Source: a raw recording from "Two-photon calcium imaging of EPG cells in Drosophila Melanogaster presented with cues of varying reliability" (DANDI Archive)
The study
Head-fixed flies walk on an air-supported ball with a visual stripe and/or wind as direction cues. The authors ask how cue reliability shapes the head-direction signal of EPG (compass) neurons, and how cues are combined and learned.

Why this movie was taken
It is one of many recordings in the collection, not chosen for what it shows. An adult female Drosophila (fly 63, 60D05/GCaMP7f) sees a bright stripe rotating in open loop, independent of her turns; stripe speed, direction and position are not in the file. Two-photon imaging of EPG neurons in the protocerebral bridge, which runs across the frame; each half maps the full circle of directions. GCaMP7f brightens with calcium. Top: fluorescence, mean of 12 planes. Bottom: rise above each pixel's 20th percentile; leftover brain movement also shows there. Clip 0 to 29.88 s, 138 frames, about 0.22 s apart (2 volumes averaged each); in-plane motion corrected, smoothed, fixed contrast, rotated 90 degrees, possibly mirrored; scale not recorded. Ball heading (given to 27 s): almost constant until about 10 s, then turning with reversals, to -130 degrees at 27 s.

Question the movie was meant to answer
Does EPG activity in the bridge change during the clip, where and when, and does any change relate to the fly's turning?

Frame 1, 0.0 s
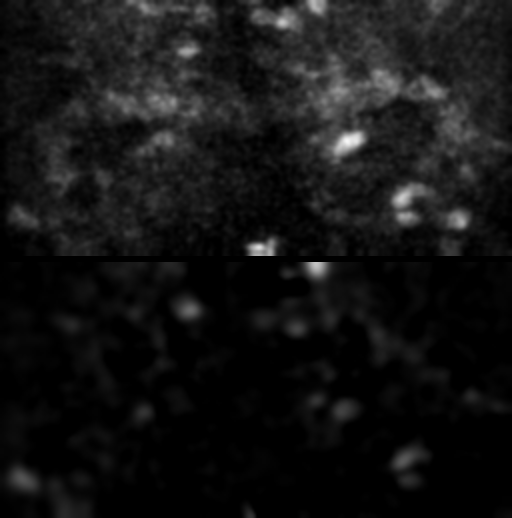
EPG neurons are the fly's compass cells. From other work, each takes input from a wedge of the ellipsoid body, where ring neurons deliver visual and wind cues, and sends its axon to one glomerulus of the protocerebral bridge. Because each half of the bridge maps the full circle, one heading should appear as a peak of calcium in both halves. Inhibition keeps that peak compact, and PEN neurons shift it when the fly turns. Here the stripe rotates regardless of her turns, so vision and self-motion can disagree, and the question is which one the peak follows, if either.

At the start the ball heading is nearly constant, so turning should give little drive to shift the compass. GCaMP7f outlines the bridge as two faint arches meeting a dim midline, and the right-hand arch is brighter, which may reflect tissue depth or expression as much as activity. Calcium above baseline is weak, with only a faint rise along the upper part of that arch and no clear matching peak in the other half. The brightest compact spots lie off the arches. They are probably cell bodies or other non-bridge structures, and their apparent rise could come from brain movement, so I would not read heading from them.

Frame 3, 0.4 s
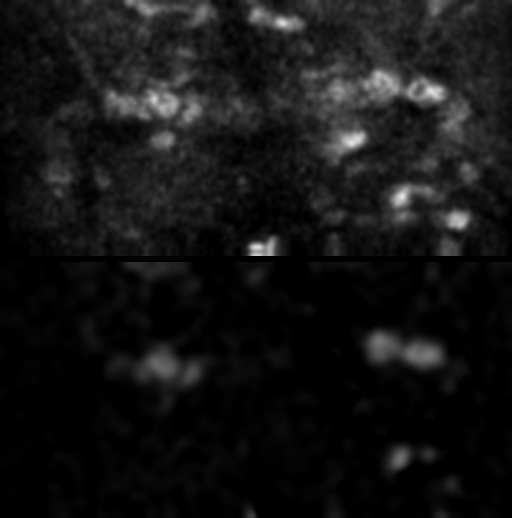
EPG neurons now show a compass-like pattern: calcium is raised in one compact group of glomeruli in each half of the bridge. In the right-hand arch it fills two neighbouring glomeruli, and in the left-hand arch one main glomerulus with weaker neighbours. The left peak lies closer to the midline, which fits other work showing that the two halves repeat the map of directions rather than mirror it. Both peaks are present at 0.2 s and hold their places at 0.4 s, slightly dimmer, as expected if inhibition confines activity to one direction and little turning pushes it along.

I would not call this a sudden onset. Several off-bridge spots vanished as the peaks appeared and the glomeruli became sharper, so the brain was probably displaced, perhaps in depth, at 0.0 s. The missing pair I noted then is therefore weak evidence that the compass was silent. Two positions this close in time cannot yet separate stripe from self-motion.

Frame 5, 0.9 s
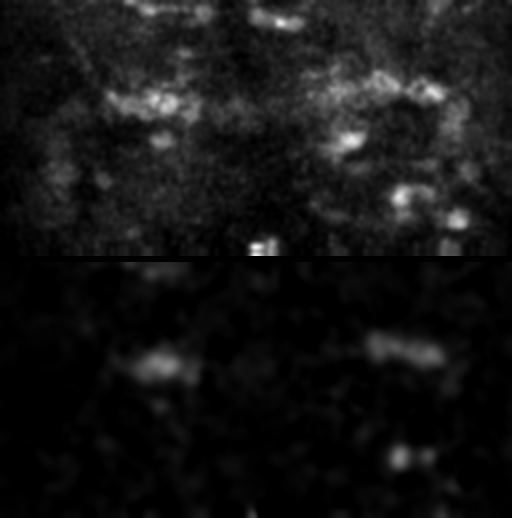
The EPG neurons hold the compass at one direction: calcium stays raised in the same glomeruli of both bridge halves from 0.4 to 0.9 s, with the ball heading almost constant. A rotation of the represented direction should move both peaks the same way along the bridge, and neither moves to a new glomerulus. The left peak brightens slightly at 0.7 s and eases back, while the right pair dims and looks less divided by 0.9 s. These unmatched changes are close to frame-to-frame flicker, so I would not read them as a turn of the compass.

Recurrent excitation balanced by inhibition probably keeps these cells firing, although GCaMP7f's slow decay carries some signal across so short an interval. Stability fits the lack of turning, but a slow stripe might also shift too little in half a second to move the peak by a glomerulus.

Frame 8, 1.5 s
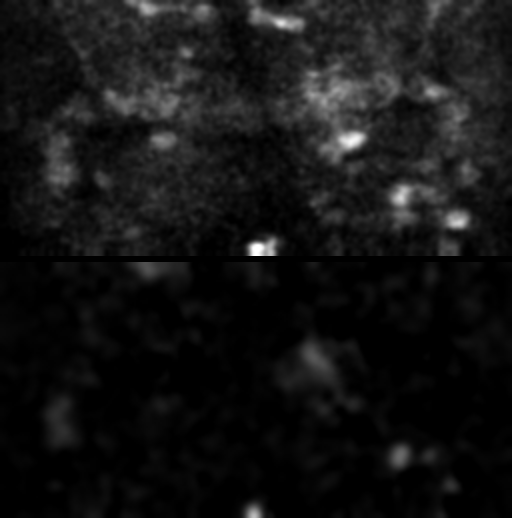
The EPG neurons leave their old direction, and weaker activity forms at a new one. Calcium in both earlier peaks falls to a trace by 1.1 s. By 1.3 s it is raised at the outer end of the left-hand arch and in the inner, midline-side glomeruli of the right-hand arch, and both sites persist at 1.5 s. The peak in each half has changed place by several glomeruli, a third to a half of the map, as a rotation of the represented direction predicts. On a circular map a step this large could have gone either way round, and the glomeruli between never clearly light up, so I can tell neither its direction nor a jump from a quick sweep.

The ball heading is almost constant, so self-motion is a poor explanation. Ring-neuron input from the moving stripe probably moved the peak, though its position is unknown and spontaneous drift remains possible. The rapid fall also suggests that ongoing firing, more than indicator decay, sustained the earlier peaks. Some midline and edge spots brighten, so slight brain movement may affect amplitudes, but it would not readily create a matched pair.

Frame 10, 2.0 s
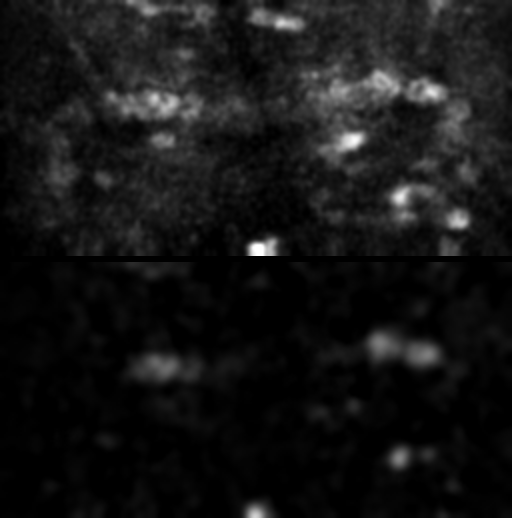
The EPG neurons bring the compass back to about its first direction, probably by carrying the peak onward round the circular map. By 1.7 s calcium is fading at the outer end of the left-hand arch, while the right-hand peak stays weak and spreads to a neighbouring glomerulus farther out. By 2.0 s two outer-middle glomeruli are active on the right and one main glomerulus, with a weaker neighbour, on the left, much like the pair at 0.4 to 0.9 s. Both peaks have moved the same way along the bridge, and the faint intermediate step on the right hints at a sweep.

The earlier step away from this direction was too large to have a clear sense, so leaving and returning could be one full turn of the compass in slightly under two seconds. A rotating stripe acting through ring neurons would produce that, whereas the fly is barely turning. One passage cannot yet rule out a backward step or spontaneous drift from a weakly held state. Brain movement is now a poor explanation, because the structures off the bridge stay nearly unchanged while the peaks move, unlike at 0.0 s.

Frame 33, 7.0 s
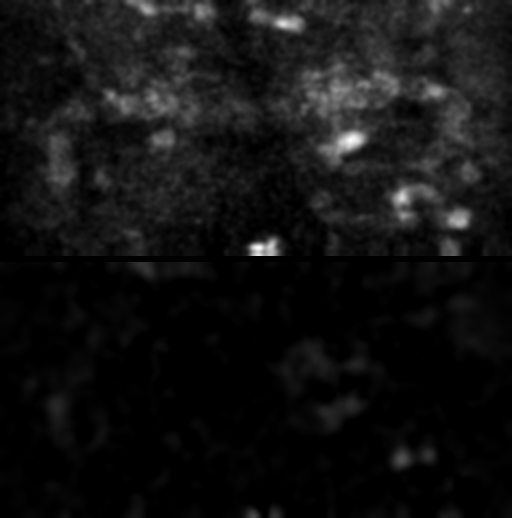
The EPG neurons keep carrying the compass round its map about every 1.9 s, but more weakly. From 2.0 to 7.0 s the original outer-middle right and main left glomeruli are active three times, at 2.0 to 2.6, 3.9 to 4.6 and 5.9 to 6.5 s. The outer left and inner right glomeruli take over between them, at about 3.5 and 5.2 to 5.5 s, and again faintly by 7.0 s. The right inner peak creeps outward at 5.7 s before the outer-middle glomeruli light, as it did at 1.7 s, and a faint glow reaches the right outer tip as the first pulse fades at 2.6 s. That order suggests travel in one direction with a wrap from one end of each half to the other. The return step is too dim to follow, so rocking is not fully excluded.

The fly's ball heading is nearly constant, so turning is unlikely to drive this. Such regular recurrence argues against random drift and favours a repeated visual input, probably the rotating stripe acting through ring neurons. Structures off the bridge hold almost still, so rhythmic brain movement is unlikely. Weaker peaks at both places could mean lower excitatory drive. In other work the EPG peak is larger at higher rotational speed (PMC9729112), but forward walking is not given here.

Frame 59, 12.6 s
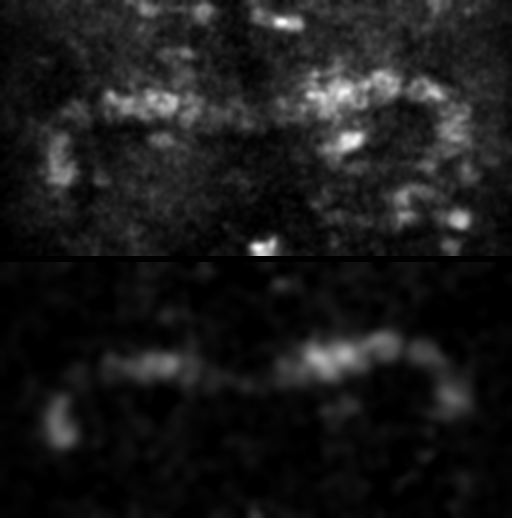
The EPG neurons now drive the compass hard, and the represented direction moves. Weak circuits continue until about 10.5 s and activity is almost silent at 10.7 s. Calcium then builds in the right-hand inner and left-hand outer glomeruli by 11.1 s and is already several times stronger than before by 11.3 s. By 11.8 s strong peaks occupy the middle of both arches, and by 12.2 s activity extends to the outer right arm. Both peaks have travelled the same way along the bridge, while the main off-bridge spots stay steady, so brain movement is now a poor explanation.

The surge coincides with the start of turning: the heading is unchanged at 10 s, about 6 degrees away by 11 s and a further 28 by 12 s. With one heading value a second, I cannot say which began first. Movement probably raised excitatory drive, as in other work, and PEN neurons may have pushed the peak, but the stripe was moving too.

By 12.6 s activity is weaker and spread across both arches. The outermost left glomeruli and the inner right ones rise while the right outer tip is still lit, so the peak is probably wrapping round the seam of its circular map. Slow GCaMP7f decay may leave the old peak visible beside the new one.

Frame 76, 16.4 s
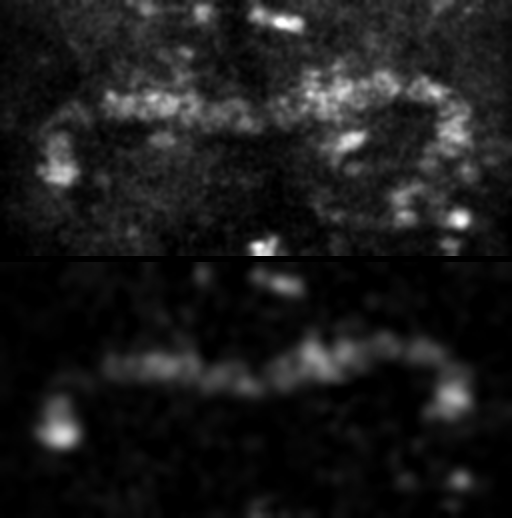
The EPG neurons are carrying the compass around its circle repeatedly in one direction. At 14.8 to 15.0 s, calcium fills the right inner and left outer glomeruli. By 15.7 to 15.9 s, it peaks strongly in the middle of the left arch and the right outer-middle and outer glomeruli. By 16.1 s, activity is trailing into the right outer arm and the left midline side, and by 16.4 s the right inner and left outer glomeruli are rising again. Each half loses the peak at one end and regains it at the other, which is clearer evidence of wrapping than the faint cycles before 10 s gave.

The pattern at 16.4 s resembles that at 14.4 s, and similar alternations occurred while the ball was nearly still. This favours the rotating stripe, via ring neurons, over turning as the pacemaker. Turning probably adds gain, since the compact peaks are stronger than before 10 s. One spot above the midline brightens during these cycles while most other off-bridge spots change less, so brain movement may modulate brightness, but poorly explains the ordered travel.

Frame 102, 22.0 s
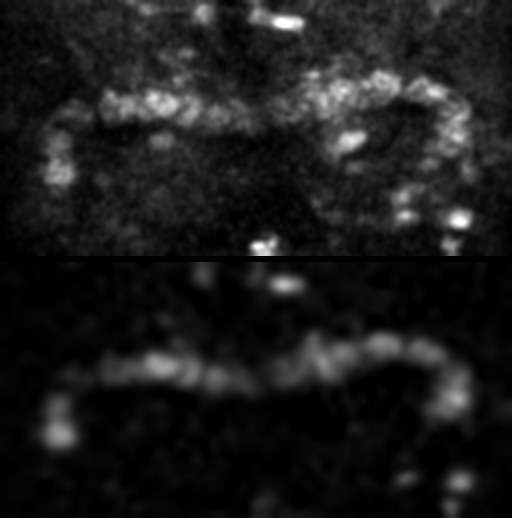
The EPG compass is still cycling strongly, but it now seems to pause at two opposite parts of its map and cross quickly between them. Activity moves toward the left midline side and right outer end at 20.1 s, then passes to the left outer and right inner glomeruli by 20.3 s, which supports wrapping. It stays there through 20.7 s, then holds the left middle and right outer-middle to outer glomeruli from 21.2 to 21.8 s. The broad activity at 20.9 and 22.0 s probably mixes old and new peaks, through volume averaging and indicator decay.

At 21.8 s the right peak also extends inward, but the left peak makes no matching move, so this is more likely a broadening than a turn back. At 22.0 s the outermost left glomeruli rise while the right outer tip is still lit, as at 16.4 s, so the compass is probably still travelling the same way.

The fly's turning still explains this poorly if the peak wraps every two seconds, since her heading changes by only about 130 degrees net. The stripe remains the likelier pacemaker, unproven without its position. An off-bridge spot above the midline brightens with the left-outer phase; it may be an EPG cell body or slight brain movement.

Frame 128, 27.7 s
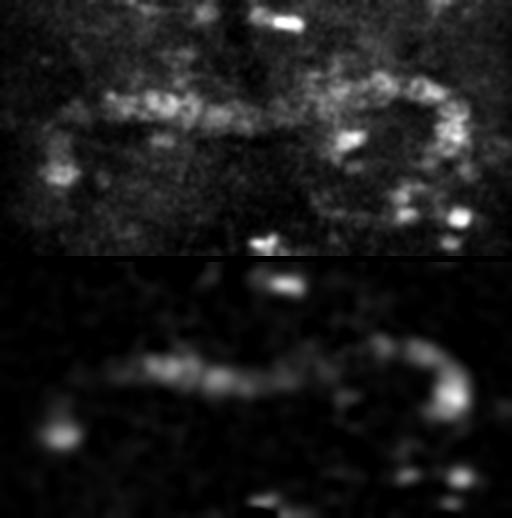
The EPG neurons are still sweeping the compass round its map about once every two seconds, as strongly as before, and the latest circuit again runs one way. By 26.2 to 26.4 s the peak occupies the left outer and right inner glomeruli. It crosses through broad activity at 26.6 s, then holds the left middle and right outer-middle to outer glomeruli at 27.0 to 27.3 s. By 27.7 s activity is retreating to the right outer tip and left midline side while the left outer end rises again, so each half hands the peak from one end to the other.

Such circuits greatly outpace her net turn of about 130 degrees, so ring-neuron input from the stripe probably sets this rhythm. Turning may supply gain, though only the timing of the brightening supports that. The uneven pace may reflect uneven visual input to the ring, but volume averaging limits the detail.

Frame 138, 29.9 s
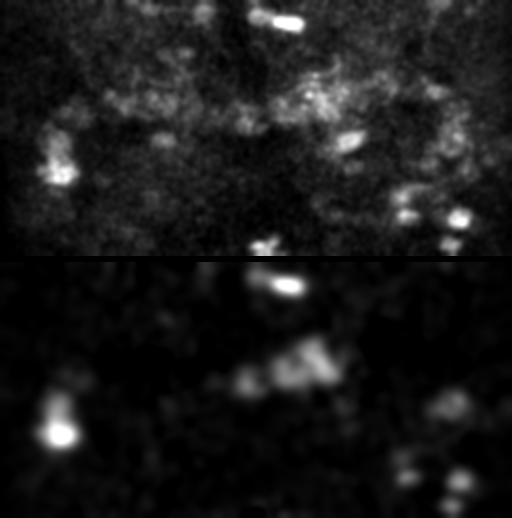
The EPG neurons complete another one-way circuit of the compass, in about 1.8 s. At 28.1 s calcium fills the left outer and right inner glomeruli. It spreads outward on the right by 28.4 s, holds the left middle and right middle-to-outer glomeruli from 28.8 to 29.2 s, then fades toward the left midline side and right outer tip at 29.4 s. By 29.9 s the starting pattern is back, with both ends of each half active together, as expected when one peak straddles the seam of a circular map.

The near repeat supports a regular external drive, probably the stripe acting through ring neurons, though its position is unknown. Ball heading ends at 27 s, so this cycle cannot be tested against turning; across the clip, turning's best-supported link is to peak strength. The spot above the midline again brightens with the left-outer phase while neighbouring spots change less, which favours an EPG cell body over brain movement.

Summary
EPG neurons carry a compass signal whose calcium peak appears once in each half of the protocerebral bridge. From other work, ring neurons bring in visual input, PEN neurons shift the peak when the fly turns, and inhibition keeps it compact.

From the start, peaks faintly alternate between left-middle with right outer-middle glomeruli (0.4 to 0.9 s) and left-outer with right-inner glomeruli (1.5 s). The left-middle glomeruli brighten 16 times, about every 1.9 s, throughout the clip. Six pulses are weak; from about 11.5 s the remaining ten are much stronger, at the same period. Averaged over cycles, the right inner peak moves outward in the weak phase as in the strong one, so the travel is probably one-way from the start. It is clearest after 11 s, when peaks leave one end of each half and reappear at the other, so the compass probably circles its map at about 190 degrees per second. The stripe, acting through ring neurons, is the likely pacemaker. The cycle is still running at 29.9 s.

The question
Partly answered. EPG activity clearly changes: it moves along both halves of the bridge throughout, and strengthens sharply between 10.7 and 11.8 s, to about six times its earlier average rise. The frames at 22.0 and 29.9 s show strong activity where those at 1.5 and 7.0 s show weak activity.

Turning does not explain the movement: the rhythm is present while ball heading is almost constant and keeps its period through turning with reversals, which nets only about 130 degrees. Turning does appear related to strength, since the increase comes in the same second or so as turning begins (heading shifts by 6 degrees by 11 s and 34 by 12 s). A second recording of this fly agrees: weak cycles at the same period for 19 s of stillness, then a similar step as turning starts. Which comes first is not resolved. Stripe following is likely but untested without stripe position, and a small turning influence cannot be excluded.

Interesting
1. EPG gain rises within about half a second to a second, as turning begins, while timing is kept. A locomotor or arousal signal may scale the bump separately from the input that positions it. In other work the bump is larger at higher rotational speed, and activating dopaminergic ExR2 neurons transiently enlarges it (PMC9729112). The step is certain and repeats in this fly; its cause is not known. Align many walking onsets to bump amplitude, with finely sampled heading and the stripe moving, still or absent, and silence ExR2 or other candidate inputs.

2. The compass seems to dwell at two roughly opposite directions and cross quickly between them, before and after the gain step. Uneven ring-neuron input, or part of the stripe's path being hidden from view, could cause this. Confidence is moderate to low because volumes are averaged and GCaMP7f decays slowly. Vary stripe speed and start position using unaveraged volumes, and image ring neurons.

3. The spot above the midline brightens with the left-outer phase once activity is strong (29.9 s), and climbs slowly over many cycles. It may be the cell body or neurite of an EPG neuron serving those glomeruli. Confidence is moderate: a neighbouring spot shows the slow climb, which could be brain drift, but not the rhythm. Correlate single planes against a static marker, or photoactivate the cell to trace its glomerulus.

